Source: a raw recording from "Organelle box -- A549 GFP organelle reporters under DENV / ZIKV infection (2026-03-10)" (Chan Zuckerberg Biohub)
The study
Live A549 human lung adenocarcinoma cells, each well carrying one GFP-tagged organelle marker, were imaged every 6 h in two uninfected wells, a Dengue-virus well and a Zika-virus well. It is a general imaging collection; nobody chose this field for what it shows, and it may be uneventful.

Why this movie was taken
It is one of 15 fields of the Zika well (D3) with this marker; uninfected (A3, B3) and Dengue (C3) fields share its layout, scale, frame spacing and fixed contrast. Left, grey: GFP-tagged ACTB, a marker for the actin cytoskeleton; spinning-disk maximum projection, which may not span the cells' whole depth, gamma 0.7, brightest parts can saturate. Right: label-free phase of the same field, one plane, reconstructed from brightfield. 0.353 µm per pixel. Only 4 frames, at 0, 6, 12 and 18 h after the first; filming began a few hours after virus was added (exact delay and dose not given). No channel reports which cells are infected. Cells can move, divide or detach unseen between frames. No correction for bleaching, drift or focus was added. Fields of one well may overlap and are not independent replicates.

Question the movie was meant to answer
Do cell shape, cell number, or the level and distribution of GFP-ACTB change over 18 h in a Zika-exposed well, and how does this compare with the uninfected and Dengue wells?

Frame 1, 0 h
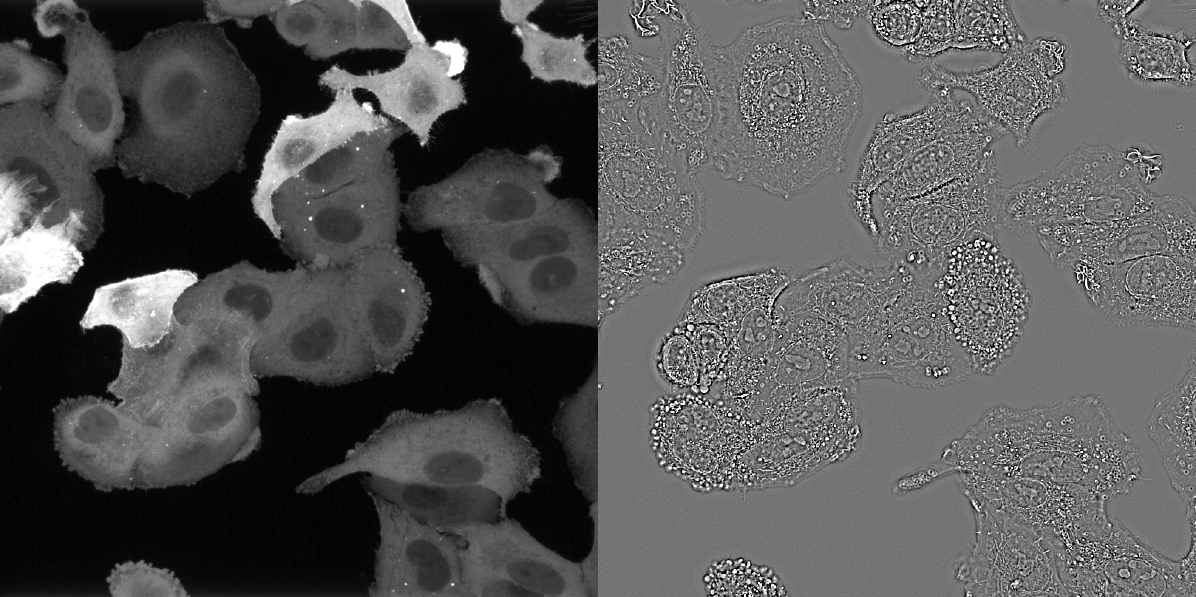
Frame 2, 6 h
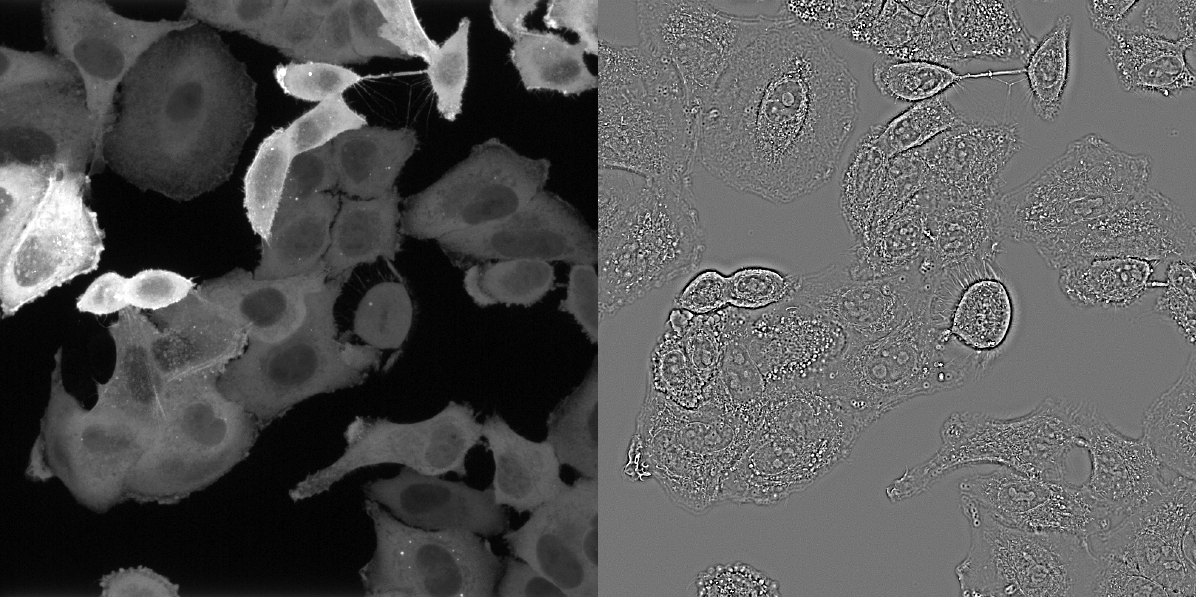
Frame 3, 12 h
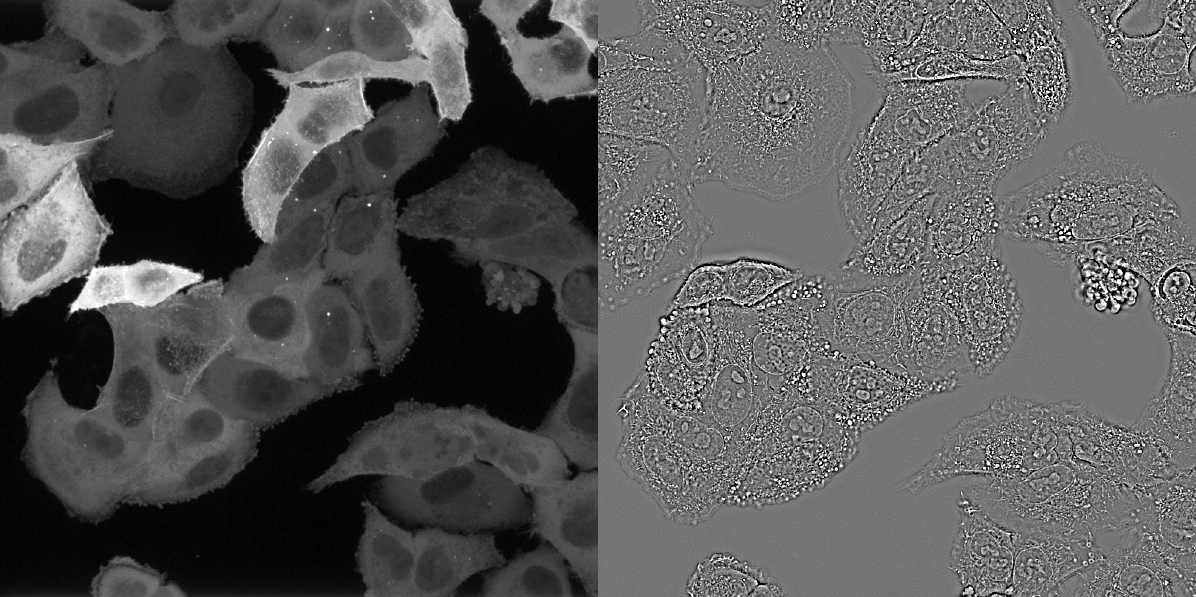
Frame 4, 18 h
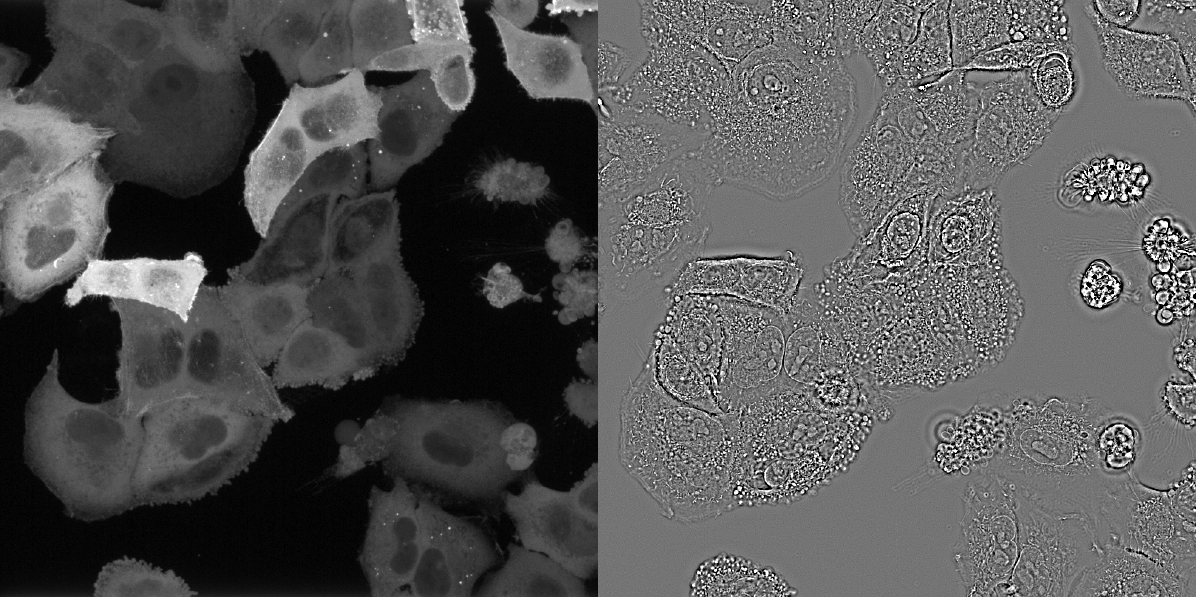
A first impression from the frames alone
A broad zone around the nucleus loses GFP-ACTB in two neighbouring attached cells. Frames: at 18 h both cells have a wide GFP-poor region, larger than the nucleus, with a sharply rimmed nucleus inside it in phase; this was not apparent at 12 h. The cells remain spread. Established: Zika remodels ER around the nucleus and can drive ER-derived vacuoles. Inference: an expanded membrane compartment displaces cytosolic actin, or the cells are changing thickness before rounding. That two touching cells change within the same 6 h suggests shared history or transfer between neighbours.

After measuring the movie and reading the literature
Actin-poor zones around nuclei in Zika-exposed cells
Two touching cells in a Zika-exposed well, probably sisters, developed a wide actin-poor zone around the nucleus within 6 hours; by eye the same look was found in 7 of 58 cells in three Zika fields and 0 of 48 in two uninfected and one dengue field, but an automatic test did not separate the groups at its preset cut-off.

Two touching dim cells in the central island change between 12 and 18 h. Each acquires a wide region poor in GFP-actin around a nucleus with a sharp phase outline, while the outer cytoplasm stays bright and the cells stay spread. Normally the nucleus is the darkest part; here the order is reversed: zone 40-64, nucleus 87-88, outer cytoplasm 139-160, linearised. The dim area, nucleus included, grows from 193 to 461 µm² and from 246 to 307 µm², against 151 to 138 and 134 to 178 µm² in the two cells just above. Normal neighbours in the same frame exclude bleaching, drift and display. The right cell already had a small dark crescent at 12 h.

At 0 h one cell with one large nucleus sits here; at 6 h two small abutting cells do. They are probably sisters, though the division was unseen. Shared descent would explain their timing without transfer, but this is one pair and untested.

By eye, the pattern occurs in 7 of 58 listed cells in three Zika fields and in 0 of 48 in two uninfected and one Dengue field. In label-masked tiles all five positives were Zika, with two uncertain Dengue tiles. These counts are exploratory: one Zika well, one Dengue field, a scorer who had seen the images. The preset ray test gave 12 of 58 Zika and 6 of 48 others, so it did not support the contrast; a stricter cut gave 9 and 0, but was chosen afterwards and includes four cells without the pattern by eye. One Dengue cell has GFP-poor holes, so vacuoles as such are not Zika-only.

What is seen is a growing GFP-poor zone. What is untested is its nature and cause: there are no z-sections, ER marker or infection marker. The best reading, about 55%, is dilated or remodelled ER excluding cytosolic actin. Thinning remains possible, and a maximum projection cannot rule it out. Leakage from dying cells is less likely because the nucleus kept most of its GFP, although it lost more (21-27%) than neighbours did (11-14%). Phase texture is granular here but smooth in ZIKV_12, so not all seven cells need hold the same structure.

The record reports none of this. Zika-induced ER-derived vacuoles are established (review PMC6971992), and Zika ER clusters merge near the nucleus in live cells (PMC10754076). Another study saw F-actin gather near the nucleus (PMC10766649). What is left as new is actin exclusion in live A549 cells and one probable sister pair: a new view of a known effect.

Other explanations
1. Thinning or local retraction (about 15%). For: a thin sheet is dim in projection; the left cell's dim area replaces cytoplasm bright at 12 h. Against: dark zone next to the thick nucleus with a bright rim outside it. Needs z-sections.
2. Leaky, dying cells losing soluble GFP-actin, with neighbours wrapping round (about 15%). For: sharp nuclear contour; rims could partly belong to neighbours; blebbing, rounded cells nearby; nuclear GFP fell somewhat more in the two cells (118 to 87 and 112 to 88, about 21-27%) than in two neighbours (90 to 77, 80 to 71, about 11-14%). Against: the zone fell far more (cytoplasm of 150-204 gave way to 40-64), whereas leakage should empty nucleus and cytoplasm together.
3. Cell-in-cell or overlying GFP-poor cell (about 6% here). For: ZIKV_12 near (70,55) has a round body in a crescent space and a second crescent-shaped, nucleus-like body. Against here: no second nucleus visible in either rim.
4. Vacuolation from stress or reporter, not Zika (about 8%). For: one Zika well; vacuolated Dengue cell; preset ray test positive in 3/32 uninfected cells. Against: none of 32 uninfected cells shows the pattern by eye.
5. Focus, bleaching, saturation or display artefact (about 1%): unaffected neighbours in the same frame.

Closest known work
Nearest opened: PMC6971992 (review, passages read), which reports that time-lapse and electron microscopy showed extensive ER-derived cytoplasmic vacuoles and paraptosis-like death in Zika-infected cells. Same: large vacuole-like spaces appearing over time under Zika. Differs: infection and ER origin were established there. The original, PMC5470047 (Monel 2017), could not be opened.
PMC10754076 (passages read): live Zika ER clusters grow, merge and converge at the nucleus. Same place and growth by merging; labels ER, and displaced actin is not in the passages read.
PMC7508361 (passages read): Zika vacuolization, nuclear alterations, less dense ER lumen in human myoblasts.
PMC9555206 (passages read): Zika vacuoles in neural progenitors; says the Monel cells were HeLa, fibroblasts and astrocytes.
PMC10766649 (passages read): Zika moves F-actin TOWARDS the nucleus at 24 h; apparent opposite, but F-actin stain rather than largely diffuse GFP-ACTB.
PMC9640912 (passages read): perinuclear ER signal rises during 20 h of live Dengue infection.
Left as new: GFP-actin exclusion leaving the nucleus brighter than its surroundings in live A549 cells, and the probable sister pair (one pair). One search found no paper on sister cells sharing a flavivirus cytopathic change.

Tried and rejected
Object score: ranked neighbouring or lobed nuclei in control and Dengue fields with real cases and failed on the right cell; no group difference from it either way. Basin count: mainly ordinary nuclei and gaps. First area segmentation: leaked; redone in boxes. Ray test from hand-listed nuclei: finds both named cells but also 6/48 in uninfected and Dengue fields at the preset cut-off; stricter cut is post hoc. The group contrast therefore rests on visual scoring. Five-movie limit left ZIKV_10, uninfected2_7, uninfected1_5 and DENV_14 unopened.

